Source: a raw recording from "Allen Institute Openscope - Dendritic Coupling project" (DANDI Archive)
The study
Awake, head-fixed mice, free to run on a wheel, watch Gabor-patch sequences and natural movies to which they were habituated, and whose patterns are violated in later sessions. A two-photon mesoscope records two depths of visual cortex at once, to compare apical dendrites with cell bodies.

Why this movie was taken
It is one of many recordings, not chosen for its content, so it may be uneventful. Male mouse 690226 (Cux2-CreERT2;Camk2a-tTA;Ai93, 168 days), primary visual cortex; layer 2/3 pyramidal neurons express GCaMP6f (brighter when calcium rises with activity). Left panel: nominal 48 µm, aimed at apical dendrites, may include upper somata. Right: nominal 185 µm, aimed at cell bodies. A bright cell can ghost at the same spot in the other panel. Recorded at 38.1 Hz, 8 raw frames averaged per frame (about 0.21 s); 143 frames, 0 to 29.84 s. Motion-corrected, smoothed, fixed contrast set separately per panel; scale not recorded. Stimuli: 'flower' forward then reversed 0.8-9.8 s; 'worms' reversed then forward 10.8-19.8 s; 'worms' forward then reversed 20.8-29.8 s; blank screen for 1 s between. Times of the direction switches are not given. Running speed is recorded as 0 throughout.

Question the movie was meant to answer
Does coupling between apical dendrites and cell bodies depend on how well visual input matches predictions?

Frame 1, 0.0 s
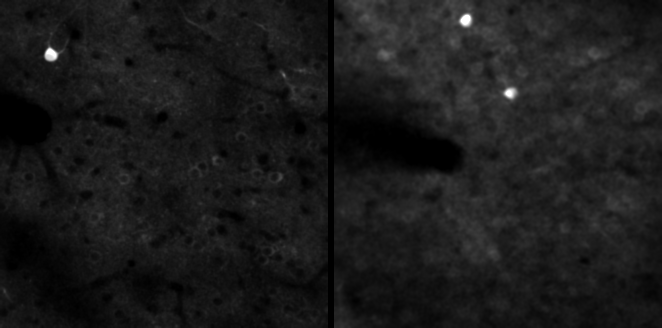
Layer 2/3 pyramidal neurons in primary visual cortex combine two input streams. Basal and perisomatic synapses receive much of the feedforward visual drive, while apical tufts near the pia receive many feedback and contextual inputs. Dendritic calcium can arise from local synaptic or regenerative events, or from spikes travelling back from the soma. The experiment asks whether the link between these compartments changes when visual input departs from what the mouse has learned to expect. GCaMP6f reports the calcium in both.

Just before the first clip, the mouse is still, facing a blank screen, and most of the network looks quiet. In the shallow plane, dim rings mark upper layer 2/3 somata whose indicator is excluded from the nucleus, set among fine neuropil and a few thin dendrite segments. Blood vessels carry no indicator and appear as dark gaps, the large one probably also shadowing tissue below.

One shallow soma with thin processes and two deeper somata are intensely bright. They may be firing, but filled nuclei could instead mean heavy indicator expression or poor health; one frame cannot decide. The faint deep spot matching the bright shallow cell's position is probably its ghost, so it is not evidence of coupling.

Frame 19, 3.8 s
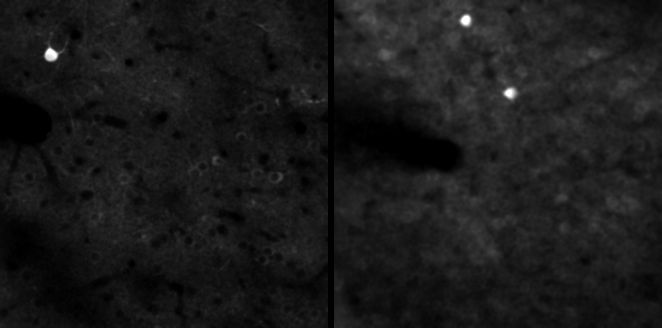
Layer 2/3 is active sparsely, with a few neurons at a time, as expected when inhibition keeps most pyramidal cells below threshold. Before the flower clip begins, the uppermost bright deep soma brightens from 0.2 s, and by 0.6 to 0.8 s a whole arbor of dendrites radiating from it lights up. This was probably a spike burst carried back into the dendrites, so that cell is responsive. The arbor fades within about a second, but the soma dims slowly and is still clearly bright at 3.8 s, longer than GCaMP6f alone would take to decay. Continued firing or slow calcium removal in an overloaded cell could explain that. The other bright deep soma and the bright shallow one stay nearly constant.

During the clip, different deep somata brighten briefly, one beside the bursting cell at 1.7 s and several scattered ones by 2.5 s, before most dim again. They may be tuned to successive movie features, but one pass cannot separate that from spontaneous firing.

In the shallow plane, thin dendrite segments come and go, with a new set lit from 3.4 to 3.8 s. Their somata cannot be traced, so local events and back-propagating spikes both remain possible. The shallow spot directly over the bursting cell is probably its ghost.

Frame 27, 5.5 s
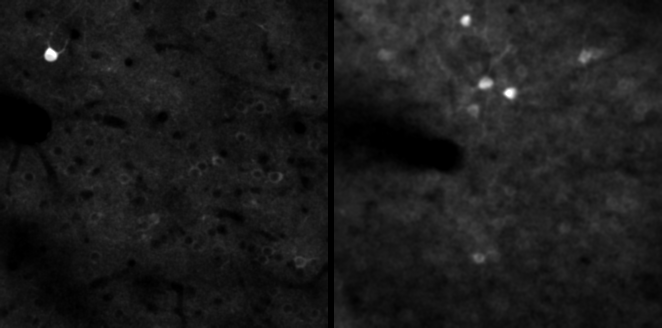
A small group of deep pyramidal neurons now becomes active in succession, probably through spike bursts. After a lull, a soma near the constantly bright deep cell brightens at 4.8 s and is still lit at 5.5 s. GCaMP6f fluorescence usually falls by half within a few hundred milliseconds, so that cell probably kept firing. A second neighbour is lit by 5.3 s and brighter at 5.5 s, as fine processes radiate from it in several directions. These are probably its dendrites, invaded by back-propagating spikes. Somata farther off also light up, while the constantly bright cell does not change.

The shallow neurons behave differently: one soma is bright by 4.4 s, falls to less than half within half a second, then holds at that level to 5.5 s, probably through further spikes. Another lights with a short process at 5.5 s. The dendrite segments of 3.8 s give way to a different set at 4.0 s, including two long ones side by side, then dim.

Nearby cells could share visual or recurrent input. If the clip's halves are equal, it reverses near 5.3 s, but the first soma rose earlier and one pass cannot establish a link.

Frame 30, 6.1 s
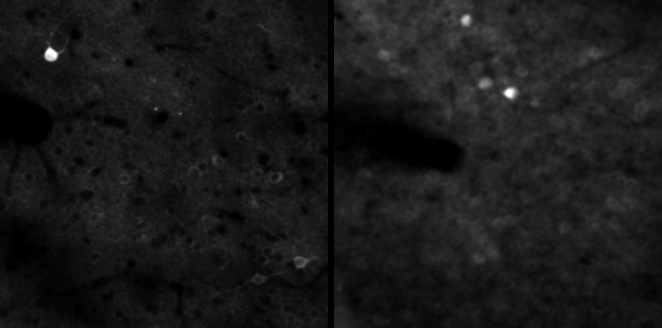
The deep group is going quiet while activity builds in a few shallow neurons. The deep soma that lit first, at 4.8 s, dims by 5.7 s and has nearly gone by 5.9 s. Its stronger neighbour, which rose second, dims steadily from 5.7 to 6.1 s but is still lit, and the outlying somata fade too. This gradual fall suggests that firing stopped or slowed, letting pumps clear calcium and GCaMP6f release it. The fine processes around the second soma vanish much sooner: within two frames of their peak they keep about a fifth of their signal while the soma keeps about 70%. Thin dendrites generally clear calcium faster because they have more membrane for their volume. The constantly bright deep cell stays unchanged, with a short process beside it lighting at 5.7 s and then weakening.

In the shallow plane, the soma that lit at 5.5 s brightens further with its processes by 5.9 s, probably from repeated spikes. A neighbour and a long thin process join at 6.1 s, perhaps through shared input. Two tiny spots appear together at 5.9 s and persist, possibly cross-sections of rising dendrites from one cell. Their parent soma is unknown, so they do not show coupling.

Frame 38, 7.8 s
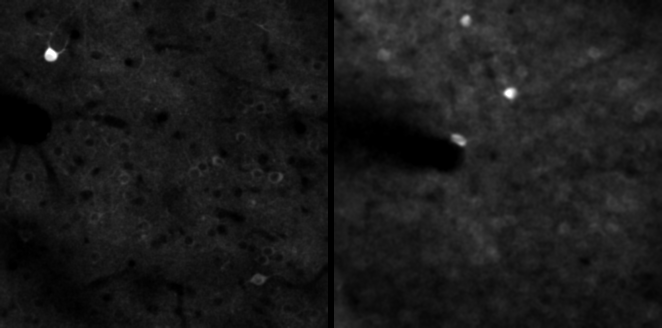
Activity passes from one sparse set of neurons to another. In the shallow plane, the soma that lit at 5.5 s has almost faded by 6.3 s, while its neighbour brightens and stays lit with processes on both sides through 6.9 s, probably from further spikes. By 7.6 s those processes have nearly vanished but the soma still glows, again fitting faster calcium clearance in thin dendrites. The staggered timing suggests the pair does not simply share one input.

The paired spots dim and disappear by about 7.1 s, as a short branched dendrite segment lights at 6.9 s and then fades; its parent cell remains unknown.

The last of the deep group goes quiet by 6.7 s. A soma against the large vessel, undetectable at 7.1 s, is strongly lit at 7.6 and 7.8 s, probably from a spike burst. Its darker centre suggests a nucleus free of indicator, and nothing bright lies at the matching shallow spot, so a ghost is unlikely. A visual trigger is possible but untested.

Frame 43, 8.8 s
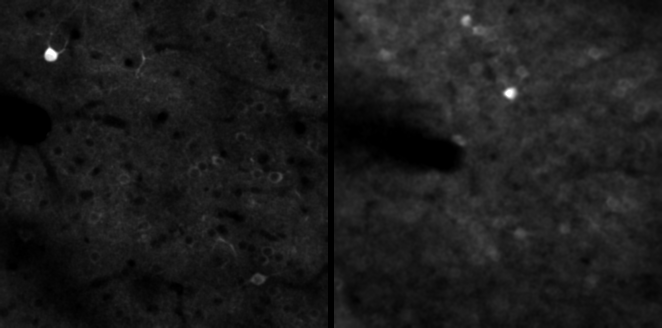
Layer 2/3 keeps handing activity to new, small sets of neurons late in the flower clip. The deep soma against the vessel stays strongly lit at 8.0 s, then dims in steps to a faint glow by 8.8 s, as expected once its burst ends and calcium is cleared. A soma far from it lights weakly at 8.2 to 8.4 s and fades. At 8.8 s two other deep somata light, one beside the early bursting cell and one with a fine process, perhaps each from a few spikes.

In the shallow plane, a branched dendrite segment lights faintly at 8.2 s and is brightest at 8.8 s, so calcium entry probably repeated. A fainter set of branches radiates from a point almost over the vessel-side soma. It is a candidate for that cell's apical tuft, but it strengthens to 8.6 s while the soma is already dimming, so it does not simply copy the somatic burst. Another segment appears only at 8.8 s, together with the two deep somata; no trunk connects them. The lower shallow soma offers a clearer case: both its processes relight at 8.6 s and dim by 8.8 s while the soma glows on, fitting brief spiking that invades its dendrites.

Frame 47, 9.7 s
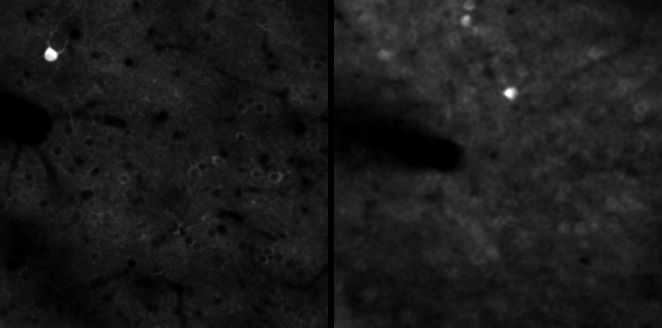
Beside the early bursting deep cell, a neighbour on the opposite flank from the one lit at 1.7 s now fires a stronger burst. Its soma, faint at 8.8 s, jumps in brightness at 9.0 s with a thin process running away from it, then fades through 9.2 and 9.5 s and is almost gone at 9.7 s. The process is clear only at 9.0 s, as expected if back-propagating spikes briefly raised calcium in a thin dendrite. At 9.7 s another soma lights just beyond the pair; staggered firing gives no sign of shared input.

The soma against the vessel is quiet by 9.2 s. The lower shallow soma dims sharply at 9.0 s and is nearly lost by 9.2 s, so its firing has probably stopped.

In the shallow plane, the branched segment disappears by 9.0 s, just as the deep neighbour peaks. At 9.2 s a different set lights, including branches radiating from a small point, perhaps where a dendrite rises and divides. These branches are brightest at 9.5 s and weaken only slightly by 9.7 s; no parent soma can be identified.

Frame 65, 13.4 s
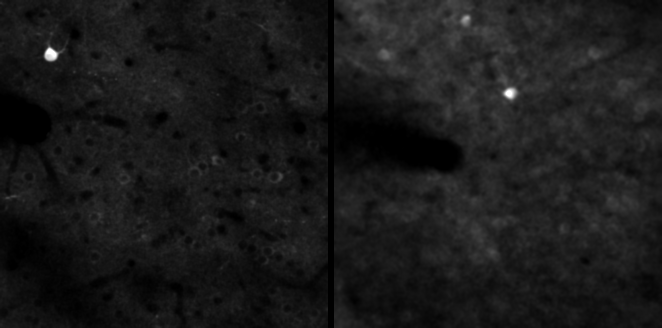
Layer 2/3 stays sparse through the blank screen and into the worms clip, with no population-wide response to its start. The deep soma that lit at 9.7 s is dark by 10.3 s, and the shallow branches radiating from a point are gone too. A short dendrite segment near the large vessel stays lit through the blank and fades only by about 11.5 s. At 10.9 s, just after the clip begins, both planes are nearly quiet, so any visual response is confined to few cells.

A distant deep soma brightens by 11.6 s, then one beside the constantly bright cell at 12.2 s; each then fades, fitting short bursts. In the shallow plane, a dim upper soma and a process beside it are lit together from about 11.8 to 12.6 s, probably one cell firing a few spikes. Nothing links it to either deep soma.

At 13.4 s a short process near the vessel's branches and a row of tiny spots light without clear somatic partners. The row could be a dendrite weaving through the plane or boutons along an axon, so it is not evidence of a dendritic event.

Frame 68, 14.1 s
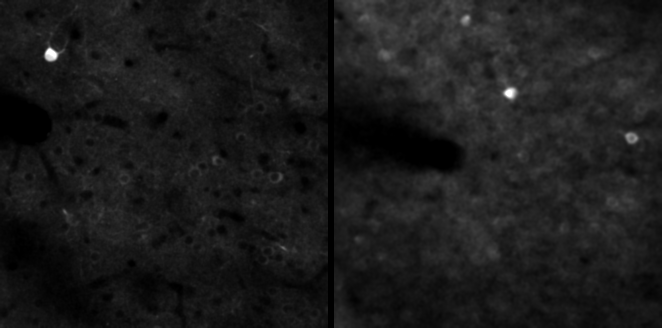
A deep pyramidal neuron far from the large vessel probably fires a burst as the worms clip continues. Its soma is undetectable at 13.7 s but strongly lit at 13.9 s, together with thin processes leaving it on both sides. By 14.1 s the processes have weakened while the soma stays bright, matching the earlier pattern of back-propagating spikes followed by faster clearance in thin dendrites. Its dark nucleus suggests healthy expression, and nothing bright at the matching shallow spot points to a ghost. Other deep somata respond only weakly: one is visible at 13.9 s and lost by 14.1 s, when two more faintly appear.

In the shallow plane, the row of spots and the process near the vessel's branches last through 13.7 s and largely vanish by 13.9 s. A different, branched segment lights as the deep soma does, and two more appear at 14.1 s, one of them on a dim upper soma with fine branches. The first coincidence could be coupling, but it lies well to the side of that soma and no trunk joins them.

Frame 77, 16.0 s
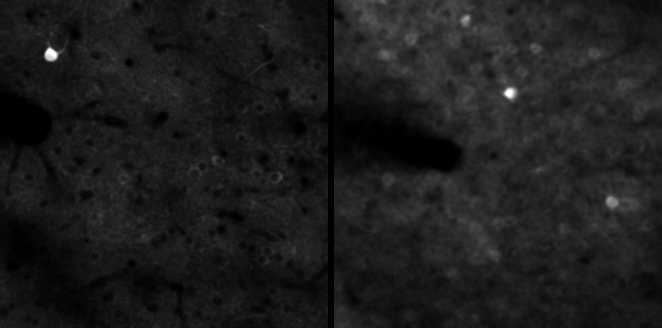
Activity passes from the isolated deep neuron to a pair of neighbouring ones in the middle of the worms clip. The isolated soma dims sharply by 14.3 s and is almost gone by 14.7 s, a fall fast enough for GCaMP6f once a short burst stops. One of the two neighbours lights at 14.5 s, as does a soma near the early bursting cell, then dims; at 15.3 s both neighbours are clearly lit. The newcomer flickers and is brightest at 16.0 s, probably firing repeated bursts, while the first fades from 15.6 s. Shared input could have recruited both, but their different courses suggest that other inputs, inhibition or intrinsic excitability set when each one fires.

A more distant deep soma brightens at 15.3 to 15.6 s and weakens by 16.0 s, when several others light around the early bursting cell, including the one seen at 14.5 s.

In the shallow plane, the segments of 14.1 s fade by 14.7 s, and a new thin dendrite segment is visible at 16.0 s. No trunk connects it to an active soma, so its calcium source stays unknown.

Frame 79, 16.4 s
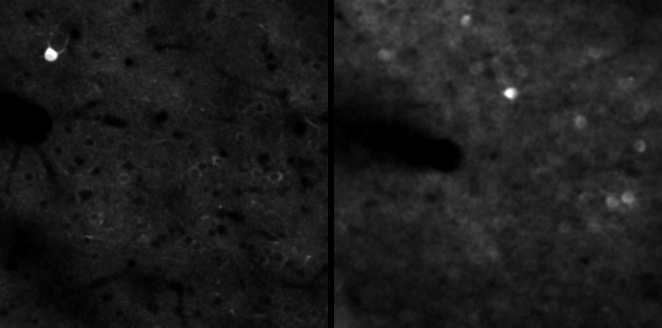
Activity among the deep pyramidal neurons shifts within a local group. The soma that was brightening at 16.0 s dims over the next two frames, so its firing has probably slowed. A soma beside it rises at 16.2 s and outshines it by 16.4 s. This may be a separate cell overlapping the neighbour that faded earlier, because its centre is slightly displaced. Two more somata, inconspicuous at 16.2 s, light together at 16.4 s, while several around the early bursting cell fade. Shared visual or recurrent input could recruit them, but one pass cannot show it.

In the shallow plane, the segment of 16.0 s is lost and two separated clusters of thin dendrites light at 16.2 s, then mostly dim by 16.4 s. Their brevity fits rapid clearance from fine branches. One cluster lights as the neighbouring deep soma starts to rise and lies only somewhat to its side, so back-propagating spikes are plausible. With no visible trunk, local dendritic events or other parent cells remain possible.

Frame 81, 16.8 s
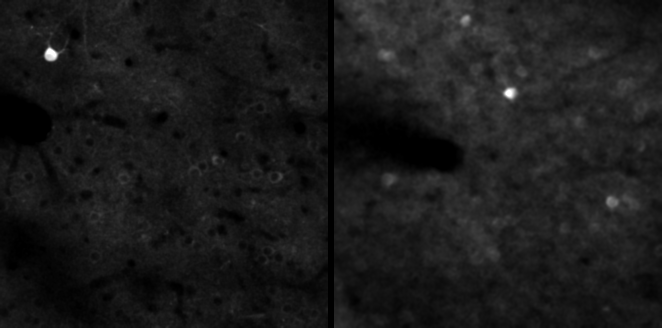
The deep neighbours trade places again: the soma that took over at 16.4 s falls to about a third of its response by 16.6 s, while the one that had been dimming brightens again by 16.8 s. The first cell has probably stopped firing and the second has probably resumed, so their bursts are again not locked together. The two other somata that lit at 16.4 s are still lit at 16.6 s and mostly faded by 16.8 s, fitting short bursts.

A soma beside the large vessel, inconspicuous at 16.6 s, is lit at 16.8 s. It lies on the other side of the vessel's shadow from the cell that burst at 7.6 s, so it is a different neuron. It may respond to this movie or fire spontaneously.

The shallow dendrite clusters have mostly gone dark by 16.6 s. At 16.8 s a long thin process and a small branching segment appear near the constantly bright cell. They light with the vessel-side soma but lie well to its side, with no visible trunk, so coupling remains a guess.

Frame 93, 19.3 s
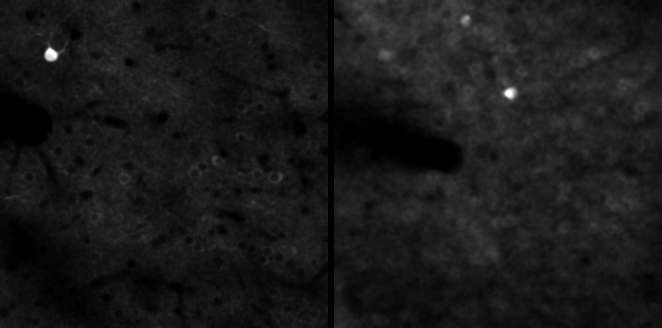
The deep plane falls quiet in the closing seconds of the worms clip, while a few shallow dendrites still light. The deep soma that had outlasted its neighbour drops to a faint glow by 17.2 s, and the soma beside the vessel is lost by 17.7 s, so both bursts have probably ended. One more deep soma flashes at 17.4 s, and after 17.8 s no soma lights strongly although the movie is still playing. The features on screen may no longer drive these cells, or inhibition may hold them below threshold.

At 17.6 s a deep spot matching the bright shallow cell's position brightens just as a long branched dendrite lights beside that cell in the shallow plane; both fade over the next two frames. This could be the bright cell firing, with its ghost below, or a deep neuron firing with its own apical branch. The shallow soma's saturated core cannot decide between them.

Thin shallow processes cross the far side at 17.2 s and vanish by 17.7 s. A short segment lights at 18.5 s, persists at 18.9 s and is gone by 19.3 s, when another appears beside the large vessel's branches. No deep soma brightens with these later segments, so local dendritic calcium is possible. Their parent cells could equally be between the planes or outside the field, so this is not evidence of uncoupling.

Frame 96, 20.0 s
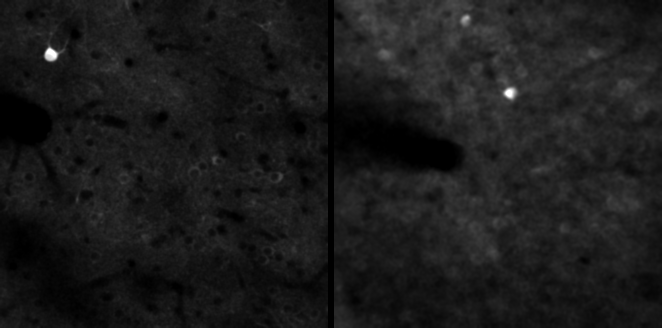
Fine dendrites account for most of the visible activity as the worms clip ends, while deep somata stay quiet. At 19.5 s, two thin shallow processes light together in the corner farthest from the constantly bright shallow cell, one running a long way through the plane, and a fainter one appears in mid-field. All are largely gone by 19.8 s. The same two processes lit together at 4.0 s, so they probably belong to one neuron. Calcium along such a length suggests a spike or regenerative event spreading through branches rather than a single synaptic input. No deep soma brightens beneath them, but the parent cell could lie between the planes or outside the field.

The segment beside the large vessel's branches lasts through 19.5 s and then fades. In the deep plane, a short process lights at 20.0 s, without a clearly lit soma of its own. It follows the change to the blank screen, but one event cannot establish an offset response. The network shows no widespread response to the movie's disappearance.

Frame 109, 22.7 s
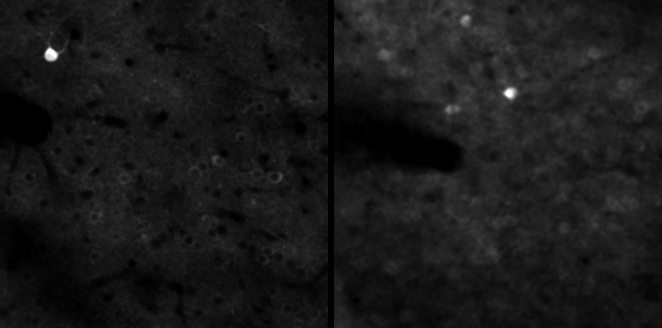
A deep pyramidal neuron between the large vessel and the constantly bright cell probably fires a short spike burst early in the second worms clip. Its soma is inconspicuous at 21.9 s, strongly lit at 22.3 s with thin processes spreading from it, and much dimmer at 22.7 s, when those processes have vanished. This again fits back-propagating spikes with faster dendritic clearance. Its darker nucleus suggests healthy expression.

It is a different neuron from the two vessel-side somata that lit at 7.6 and 16.8 s, and it showed no comparable burst earlier. Its response could be tuned to something in this clip or be spontaneous; a single event cannot tell.

Before this burst, the short deep process is lost by 20.8 s and clip onset brings no widespread response. A distant deep soma lights at 21.9 s, then fades. The shallow plane shows no dendritic event above the bursting soma, so calcium that filled its deep-plane dendrites left no visible signal in the overlying shallow plane, though a branch could run outside it.

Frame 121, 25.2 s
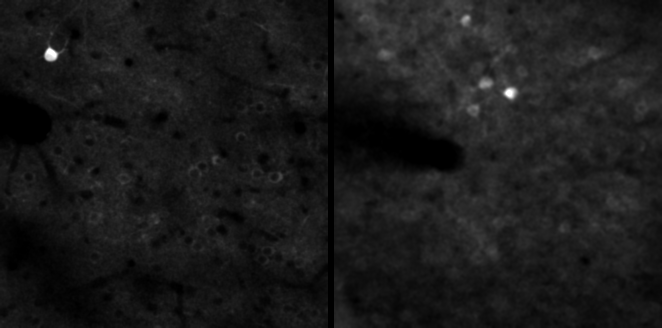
Layer 2/3 goes nearly quiet, then recruits two neighbouring deep pyramidal neurons. The previous burst has ended, with its soma lost by 23.1 s, and apart from a faint soma at 23.7 s no deep soma lights until 24.4 s, although forward worms is probably still playing. At 25.2 s two somata near the constantly bright cell are strongly lit with fine processes around them. Spike bursts invading dendrites are likely, and shared input is possible. They occupy the same positions as the pair active around 5.5 s, so they are probably the same two neurons.

In the shallow plane, two long thin dendrites are faint at 24.0 s, bright at 24.2 to 24.4 s and gone by 24.8 s. They are the pair seen at 4.0 and 19.5 s. The shallow soma that was bright at 4.4 s follows them again, lit from 24.4 s and still glowing at 25.2 s. Dendrites, shallow soma and deep pair therefore repeat their earlier order about 20 s later, at the same delay into a different forward-then-reversed clip. A deep soma somewhat to the dendrites' side is lit only at 24.4 s. That would fit coupling, but the dendrites appear first and no trunk connects them, so a local dendritic event or another parent cell remains possible.

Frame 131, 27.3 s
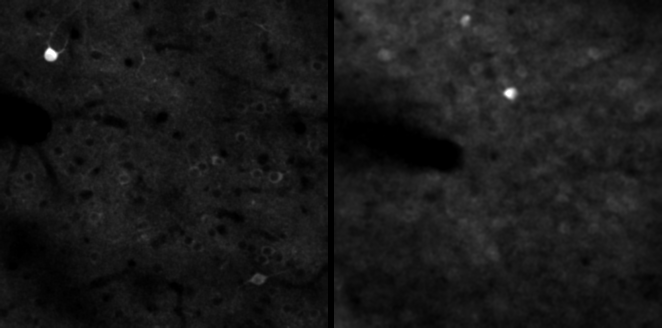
The two deep neighbours reach the peak of their burst and then fall silent as firing passes to a pair of shallow neurons. Both deep somata are brightest at 25.4 s, together with a wide arbor of dendrites radiating from them. By 25.8 s the arbor is almost gone while the somata still glow. One soma is nearly lost by 26.3 s and the other by 26.9 s, so the latter probably kept firing longer. No shallow dendrite lights directly above them during the burst.

In the shallow plane, a soma with processes lights at 25.6 s, strengthens at 25.8 s and fades by 26.3 s, as its neighbour lights. That cell brightens by 26.7 s with long dendrites on both sides; by 27.3 s these have weakened more than the soma, again fitting back-propagating spikes and faster dendritic clearance.

This is the same pair, at the same positions and in the same order, as at 5.5 to 6.9 s. Together with the deep pair it extends a repeat that keeps to a 20 s spacing, equal to the interval between the two forward-then-reversed clips. The branched dendrite segment of 6.9 s also relights at 26.9 s, without a lit deep soma beneath it.

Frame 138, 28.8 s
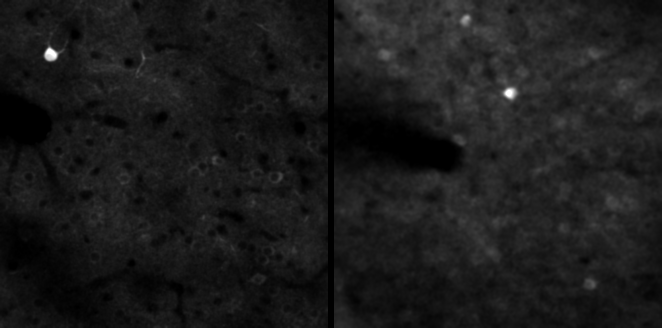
A deep pyramidal neuron against the large vessel takes over as the lower shallow cell goes quiet. It is the cell that burst at 7.6 s. Its soma, barely detectable at 27.3 s, is clear at 27.5 s, brightest at 27.9 s, then sinks to a faint glow by 28.8 s. That decline is slow for GCaMP6f after one short burst, so some firing probably continued. A distant deep soma lights faintly at 28.4 s, and a different one beside it at 28.8 s.

The shallow cell has lost its processes and most of its somatic signal by 27.7 s. The branched shallow segment dims with it, then relights at 28.4 s and strengthens to 28.8 s, well to the side of the vessel cell with no visible trunk. The fainter branches almost over the vessel cell are already lit by about 26.9 s, before that soma, and are brightest near 28.4 s, after its peak. A tuft driven only by spikes from this soma should not lead it, so another parent cell or independent dendritic input is likely.

The vessel-side burst and both sets of branches repeat the events near 7.6 to 8.8 s at the same point in another forward-then-reversed clip. With cell positions matching, this points to activity locked to the clip rather than chance.

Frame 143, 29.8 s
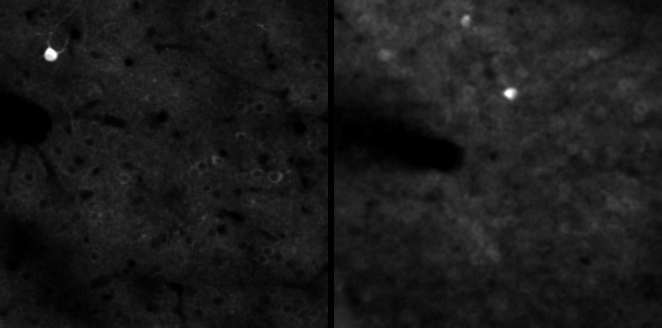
A deep pyramidal neuron beside the early bursting cell fires what is probably the last strong burst. Its soma jumps in brightness at 29.0 s, is weaker at 29.2 s and almost gone by 29.6 s, while the early bursting cell barely changes. The vessel-side and distant deep somata fade as their bursts end, and the shallow branched segment is almost dark at 29.0 s. From 29.2 s the branches radiating from a point light up, and at 29.4 s a thin process near the large vessel joins them; both did so from about 9.0 to 9.7 s.

This neuron also fired at 9.0 s, 8.2 s into its clip. In both passes the branched shallow segment peaks one frame before it, but the segment also lights at 6.9 and 26.9 s with this soma silent, so coupling is not shown. From about 3.2 s after clip onset to its end, the population repeats almost step for step at a 20 s lag; the first three seconds do not. The main cells of the series stayed silent throughout the reversed-then-forward worms clip. If clip halves are equal, reversed worms played both then and just now, so the named content does not predict the series. Presentation order or mislabelled clips are candidates. Without traced trunks or a comparison of expected with unexpected stimuli, the recording cannot settle whether prediction alters dendrite-soma coupling.

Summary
Layer 2/3 pyramidal neurons combine visual drive near the soma with contextual input to their apical tufts, and GCaMP6f reports calcium in both. In this still mouse, activity stayed sparse, with small, changing sets of neurons probably firing short bursts. One deep cell burst at about 0.2 to 0.8 s, lighting its whole visible arbor, then dimmed over roughly ten seconds. A deep pair fired around 4.8 to 6.1 s, two shallow neurons from 5.5 to 8.8 s, a cell against the vessel at 7.6 s and a deep neighbour of the early cell at 9.0 s. Different deep cells fired during reversed-then-forward worms, notably at 13.9 and 14.5 to 17.0 s; apart from brief flashes at 17.4 and 17.6 s, somata then fell quiet while shallow dendrites still lit until 19.5 s. In forward-then-reversed worms, the same cells repeated the first series from about 24.0 s to the end. Neither clip starts nor blanks evoked an obvious population-wide response. Inhibition probably helps keep firing this sparse, but it was not measured.

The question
The movie does not answer it. Several neurons show soma and dendrites active together within one plane: the early deep cell at 0.6 s, the deep pair at 5.5 and 25.4 s, the lower shallow cell at 8.6 and about 26.7 s, and deep cells at 13.9 and 22.3 s, consistent with back-propagating spikes. Across planes, the evidence is only coincidence. Some strong deep bursts, as at 22.3 and 25.4 s, had no visible dendritic signal directly above them. Branches almost over the vessel-side cell lit near its bursts but peaked later, and in the second pass also started earlier. A branched segment peaked one frame before the deep neighbour in both passes, yet also lit without it. Shallow events at 18.5 to 19.5 s lack a lit deep soma, but their parents may be out of view. No trunk was traced, and nothing here compares expected with unexpected input, so dependence on prediction is untested.

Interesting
First, the series of dendrites, deep pair, shallow pair, vessel-side cell, branched segments and deep neighbour recurs at the same positions 20 s apart, equal to the spacing of the two forward-then-reversed clips. The match starts about 3 s into each clip. Sparse, precisely timed episodes are a known form of movie response in mouse visual cortex (PMC8397750), but these clips are recorded as different movies, and the main cells were silent in the reversed-then-forward clip. I am confident of the repeat and unsure of its cause: locking to presentation order, mislabelled clips or a slow internal rhythm. Checking the stimulus log and comparing many repeats with shuffled timing would test it.

Second, one shallow and one deep soma look filled and constantly bright from 0.0 to 29.8 s. In a recording of this mouse 26 days earlier, what is probably the same shallow cell was an ordinary ring with a dark nucleus, so it seems to have filled since. Progressive nuclear filling by GCaMP has been linked to weaker responses (PMC9699699), making overexpression or poor health more likely, though display saturation could still hide transients, as the events beside the shallow cell at 17.6 s suggest. Unclipped traces and intermediate sessions would help.

Third, fine processes lose their signal before their somata. Scaled to their own peaks, the deep pair's dendrites keep about a fifth to a third of their signal two frames later, when the brighter soma keeps about 70%. I am fairly sure of this pattern, and it is more than dim dendrites becoming undetectable. Faster clearance is likely, but somata that fire for longer could look the same; decays at 38.1 Hz after single events would separate these.

